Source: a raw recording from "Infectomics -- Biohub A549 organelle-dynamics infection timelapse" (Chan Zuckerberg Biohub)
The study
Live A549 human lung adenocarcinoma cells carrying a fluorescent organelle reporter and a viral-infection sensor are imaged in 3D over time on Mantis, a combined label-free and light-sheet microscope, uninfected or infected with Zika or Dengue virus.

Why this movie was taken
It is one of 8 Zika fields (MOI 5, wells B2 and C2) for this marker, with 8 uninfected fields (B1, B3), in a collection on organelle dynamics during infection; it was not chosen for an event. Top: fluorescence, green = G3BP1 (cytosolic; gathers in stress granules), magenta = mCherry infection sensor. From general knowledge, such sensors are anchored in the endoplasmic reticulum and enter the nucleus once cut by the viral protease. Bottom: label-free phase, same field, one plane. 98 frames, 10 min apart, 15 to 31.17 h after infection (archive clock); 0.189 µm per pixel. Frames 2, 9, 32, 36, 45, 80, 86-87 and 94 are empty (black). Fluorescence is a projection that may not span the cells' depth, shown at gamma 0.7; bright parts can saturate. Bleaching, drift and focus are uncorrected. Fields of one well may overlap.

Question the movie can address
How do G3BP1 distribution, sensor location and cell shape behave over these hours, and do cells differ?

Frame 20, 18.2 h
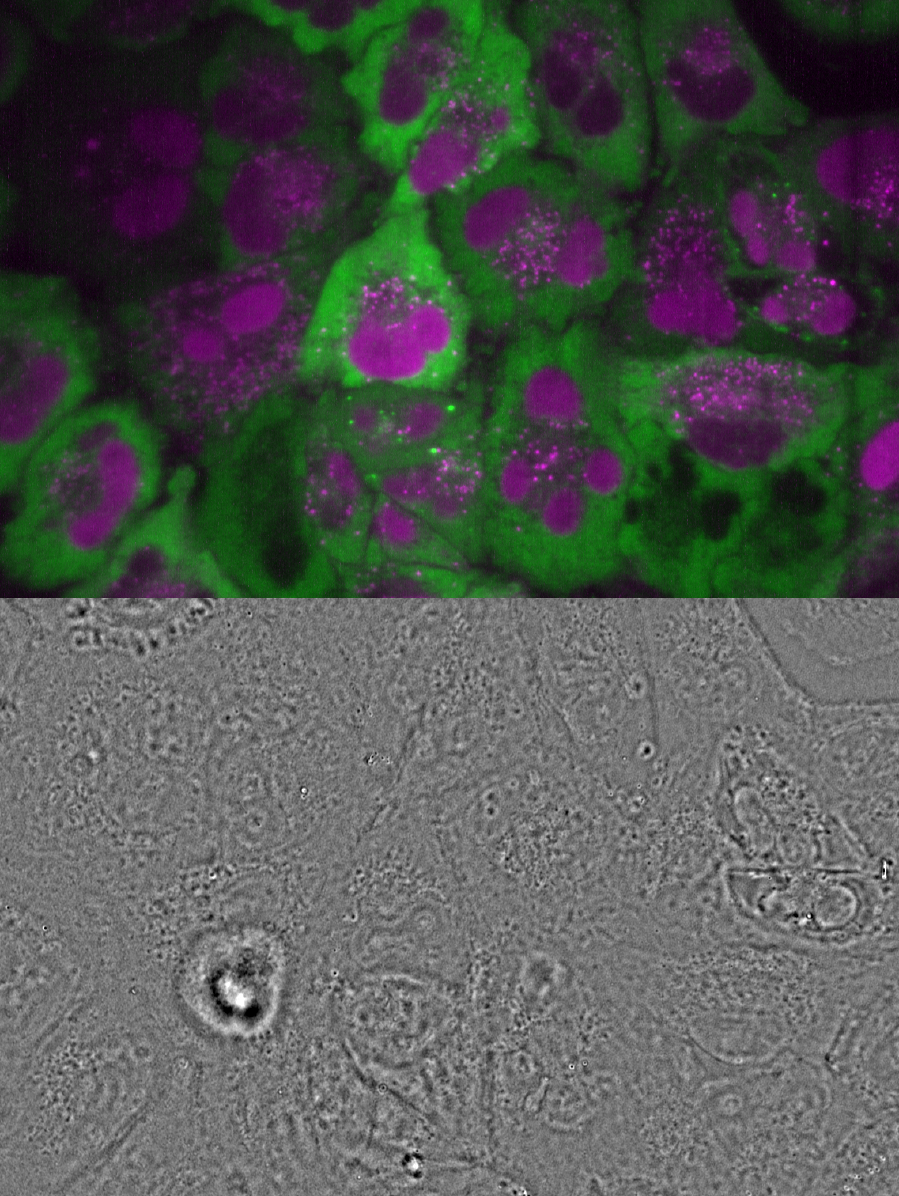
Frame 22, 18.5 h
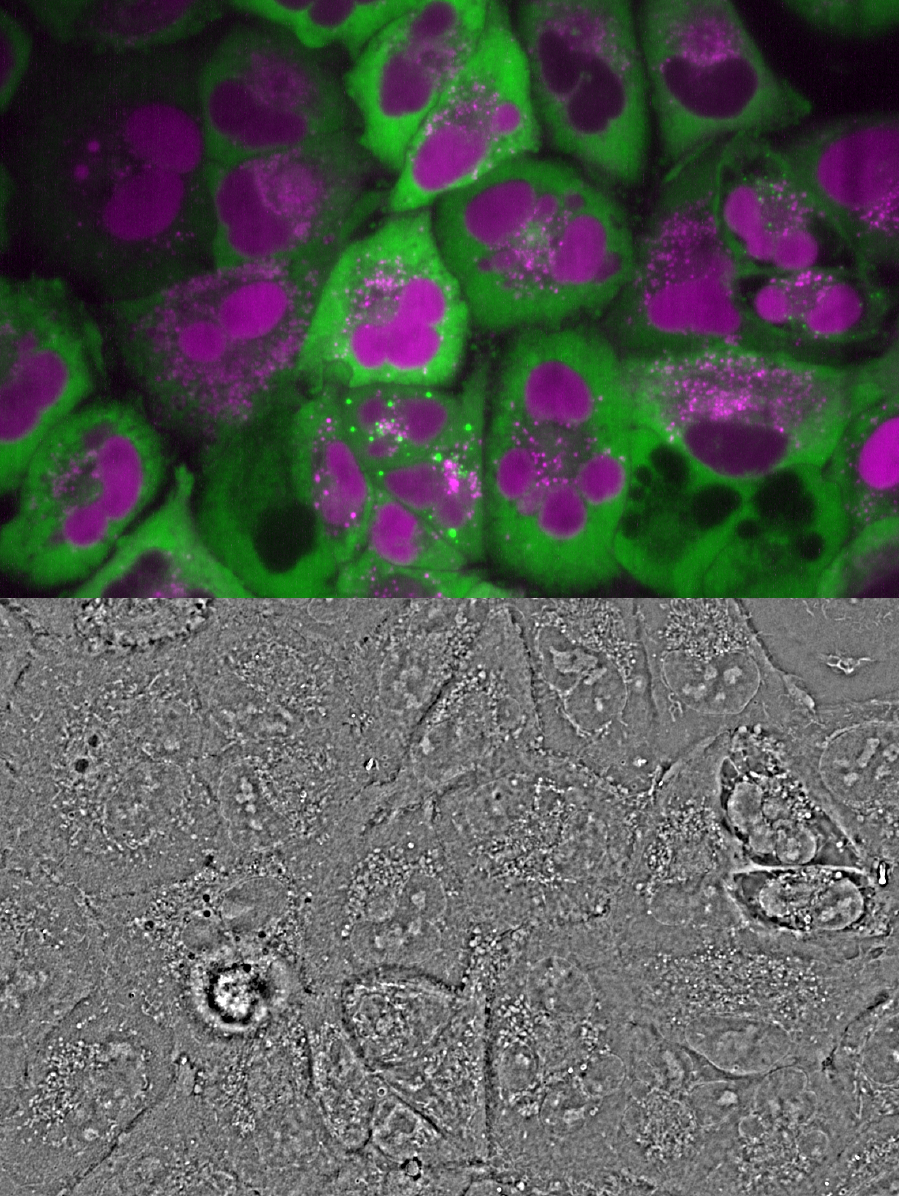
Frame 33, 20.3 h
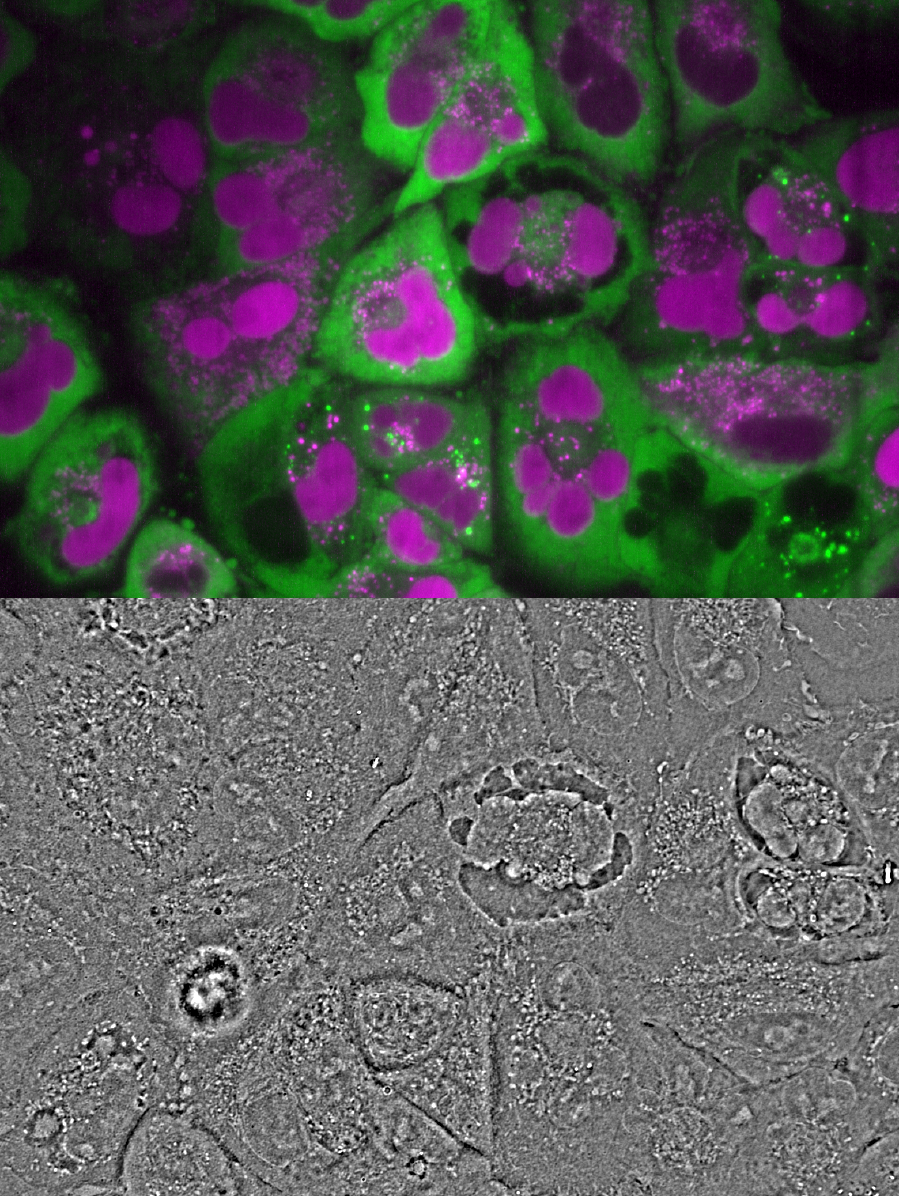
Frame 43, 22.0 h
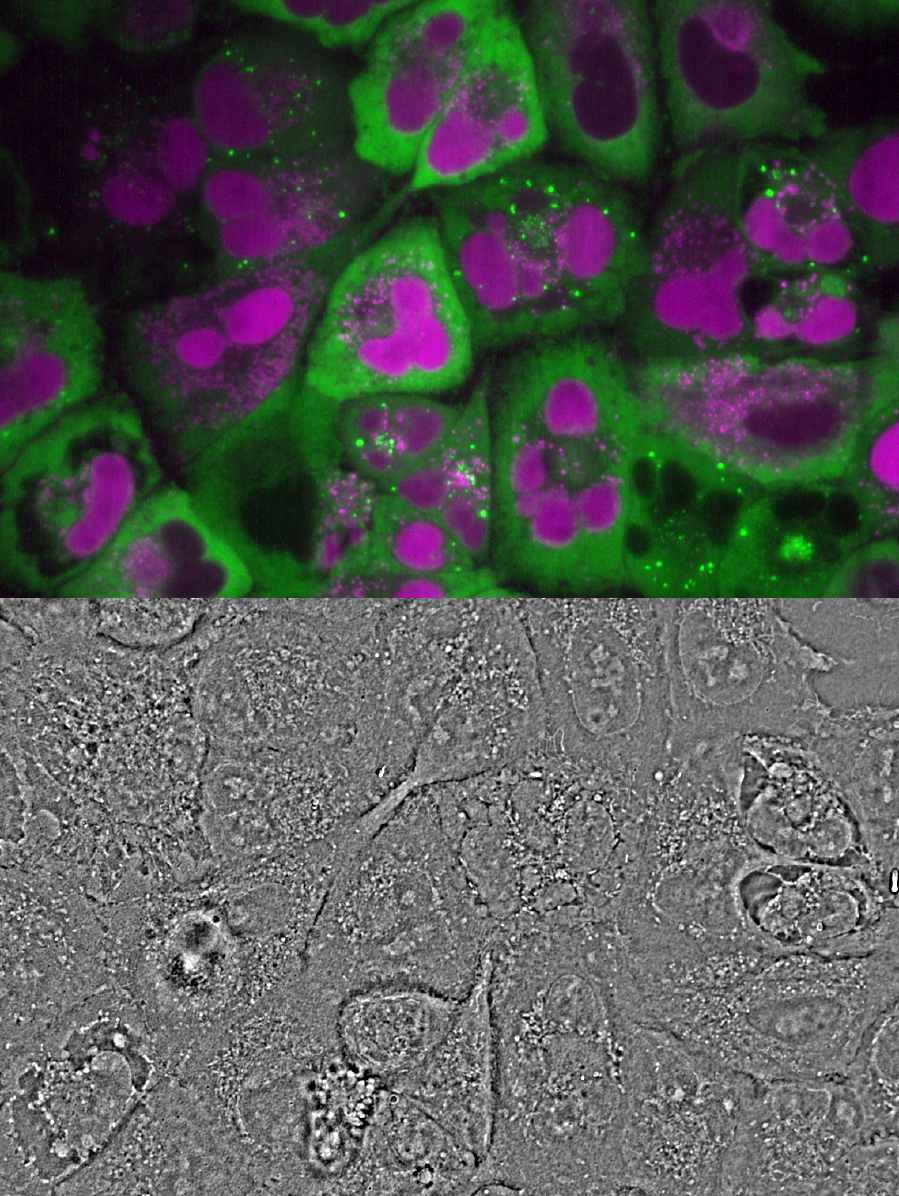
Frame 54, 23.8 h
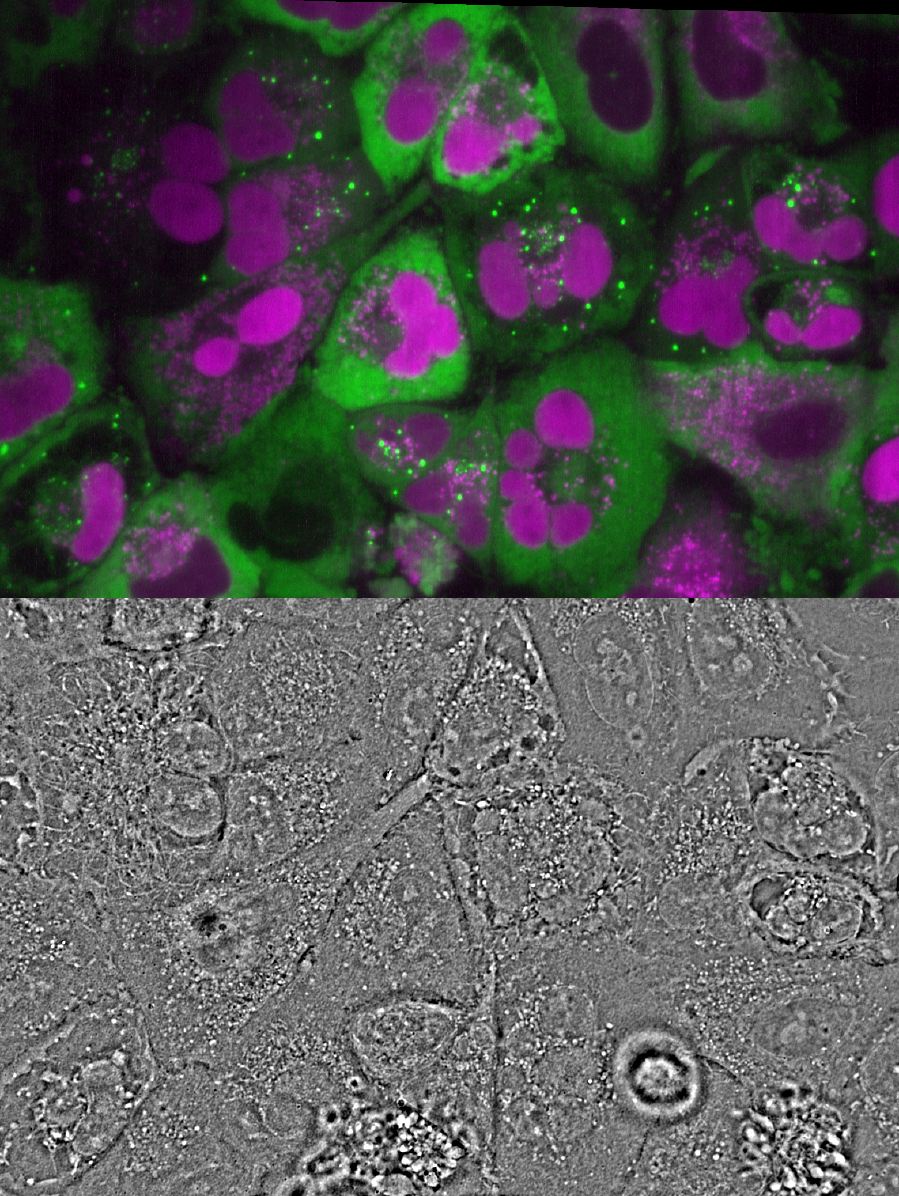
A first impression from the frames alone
G3BP1 condenses in several separate cells within the same 20 minutes, as one cell's vacuole ring collapses. Seen: between 20.7 and 21.0 h the central cell's peripheral ring disappears and many G3BP1 dots appear in it. Dots also appear in the upper-left daughters, whose sensor is only reaching the nucleus, and in a sensor-negative cell. They then persist for hours through focus changes. Known: stress-granule assembly is switch-like, but cell-autonomous infection would normally give scattered onset times. Inference: a field-wide trigger (osmotic or thermal change, light dose, secreted factor) acted on cells near threshold, or the timing is coincidence. Empty frame 36 falls inside this interval, so an instrument disturbance is a real alternative.

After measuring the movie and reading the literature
G3BP1 dots appear in five cells together
In one Zika-infected field, 5 of the 14 measured cells that had no clear G3BP1 dots (two of the five are sisters) gained them within the same 20 minutes; the dots are real, but whether the shared timing is chance, kinship or a common trigger could not be settled.

What could not be tested comes first. There are no instrument logs, no granule or dsRNA markers and no lineage-resolved onset times across fields, so the cause of the shared timing is open.

The observation itself is sound. Between frames 35 and 37 (20.7 to 21.0 h) G3BP1 dots appear in 5 of 14 measured regions that lacked clear dots: a dim binucleate cell at upper left, two daughters beside it, the central binucleate cell and a sensor-negative cell at lower right. Nine do not change and four already had dots. The tile detector peaks at frame 37, 19 tiles against 9 for the next frame. Shift is zero, mean green nearly constant, and the central cell's vacuole ring breaks up in phase as well. Most G3BP1 stays diffuse: regional medians change by -8 to +8%, so the cells gain dots but are not shown to empty their cytosol. The central cell's count was already rising before frame 36.

Is the timing shared for a reason? Two of the five are sisters, born at frames 8-11, and a third touches them. If all five are independent, P=0.00035; with sisters merged, 0.006; with the touching trio merged, 0.065; with the detector's merged bursts, 0.34, from a detector that misses one known cell. All are post hoc. Other cells in the field switched near frames 28, 31 and 46, and single cells switched alone in two other C2 fields at 38-39. On the other side, bursts at frames 36-38 across the five infected fields number 6 of 88 where about 2.8 are expected, and 7 at 51-52 where about 1.9 are expected. I therefore put coincidence plus kinship at 55%, local coupling at 25% and a wider trigger at 12%.

An imaging disturbance at empty frame 36 is a fair worry, since a neighbouring field dims then, but empty frame 32 gave no jump and the dots persist. Vacuole collapse fits one of the five cells only, and elsewhere dots followed vacuole opening.

The one uninfected movie had no bursts, which suggests but does not establish dependence on infection. Whether the dots are stress granules or the RNase L-dependent bodies known in A549 cells cannot be told. Fast paracrine granules exist for a calicivirus. The record has no paper. What is left is a set of live onset times and one sister pair worth a proper test.

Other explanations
1. Short-range signal or shared history in touching cells: about 25%. For: UL, A, B touch and switch together; two are sisters. Against: neighbour O does not switch; D is distant; no transfer was seen or tested.
2. Field- or well-wide trigger acting on cells near threshold: about 12%. For: 19-tile peak; 6 bursts at frames 36-38 over five infected fields. Against: 9 of 14 regions unresponsive; other fields show one burst each, spread over 36-39, or none (B2_001001); uninfected none. Non-responders do not exclude it, since cells may differ in threshold.
3. Imaging disturbance or focus alone: about 5%. For: frame 36 is empty here and dim in C2_001000 (mean 140->107->138); contrast rises slightly. Against: no dots gained after empty frame 32; dots persist; neighbours unchanged; phase changes in C. Frame 57 dims all six movies, so onsets at 58-60 are unreliable.
4. Vacuole collapse causes the dots: about 3%. It coincides in C (1 of 5 switching cells); A, B, D show no ring; in C2_001000 dots come one frame after vacuoles open up, not on collapse.
Separate question, undecided: stress granules or RNase L-dependent bodies.

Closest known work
Nearest: PMC7008361 (passages read): live A549 cells after poly(I:C) form small punctate RNase L-dependent bodies, 261 min on average against 400 min for stress granules in RNase L-knockout cells. Same cell type and similar dots; differs in stimulus and reporter (PABPC1 in the live A549 work). 
PMC8976915 (passages read): calicivirus supernatant makes paracrine G3BP1 granules within 10-20 min. A possible route to synchrony; differs in virus, and those granules disassemble faster than stress granules.
PMC6613768 (passages read): Zika, MOI 5, 24 h, fixed Huh7: about 10% of infected cells have TIA-1 granules. Differs in cell line, marker, no time course.
PMC5225315 (passages read): flaviviruses suppress granules in Huh7; cites few sporadically oscillating granules in dengue.
PMC8177694 (passages read): RNase L effects on mRNA export vary between cells.
PMC5531678 (not opened; abstract opening): Zika inhibits granule assembly.
Left as new: only live onset times of G3BP1 dots in Zika-infected A549 cells and one sister pair switching within 20 min. No report of sister or neighbour synchrony was found in ten or fewer searches, which is not proof of absence.

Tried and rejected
Low-threshold whole-field count: about 1,000 spots, mostly not granules; replaced. First tile script returned nothing; rerun. Focus, drift and empty-frame artefact as the sole cause: tested, not supported. Clock-time event across fields: not excluded; see the 36-38 and 51-52 counts.
Other large bursts: C2_000001 frame 28 is chiefly one very large cell, frame 79 mainly one cell; its 26-tile burst at frame 60 follows the shared frame-57 dimming; the main movie's 16-tile burst at 77 was not inspected. Further synchronous groups are therefore not excluded.
Detector limits: misses E (known case), merges touching cells, fires on rounding cells; zero bursts in the uninfected movie is from one of eight fields, and dots weaker than the sensor signal are removed.
Projection: it may not span the depth, so "onset" means first visible. Dots moving into the sampled depth could give this in one cell; five cells at once with unchanged cells between them makes it unlikely. Display gamma is fixed and was inverted before counting; no averaging over frames made the dots, which are visible in single frames. Not opened: three infected and seven uninfected fields. B2_000001 was not viewed by eye.

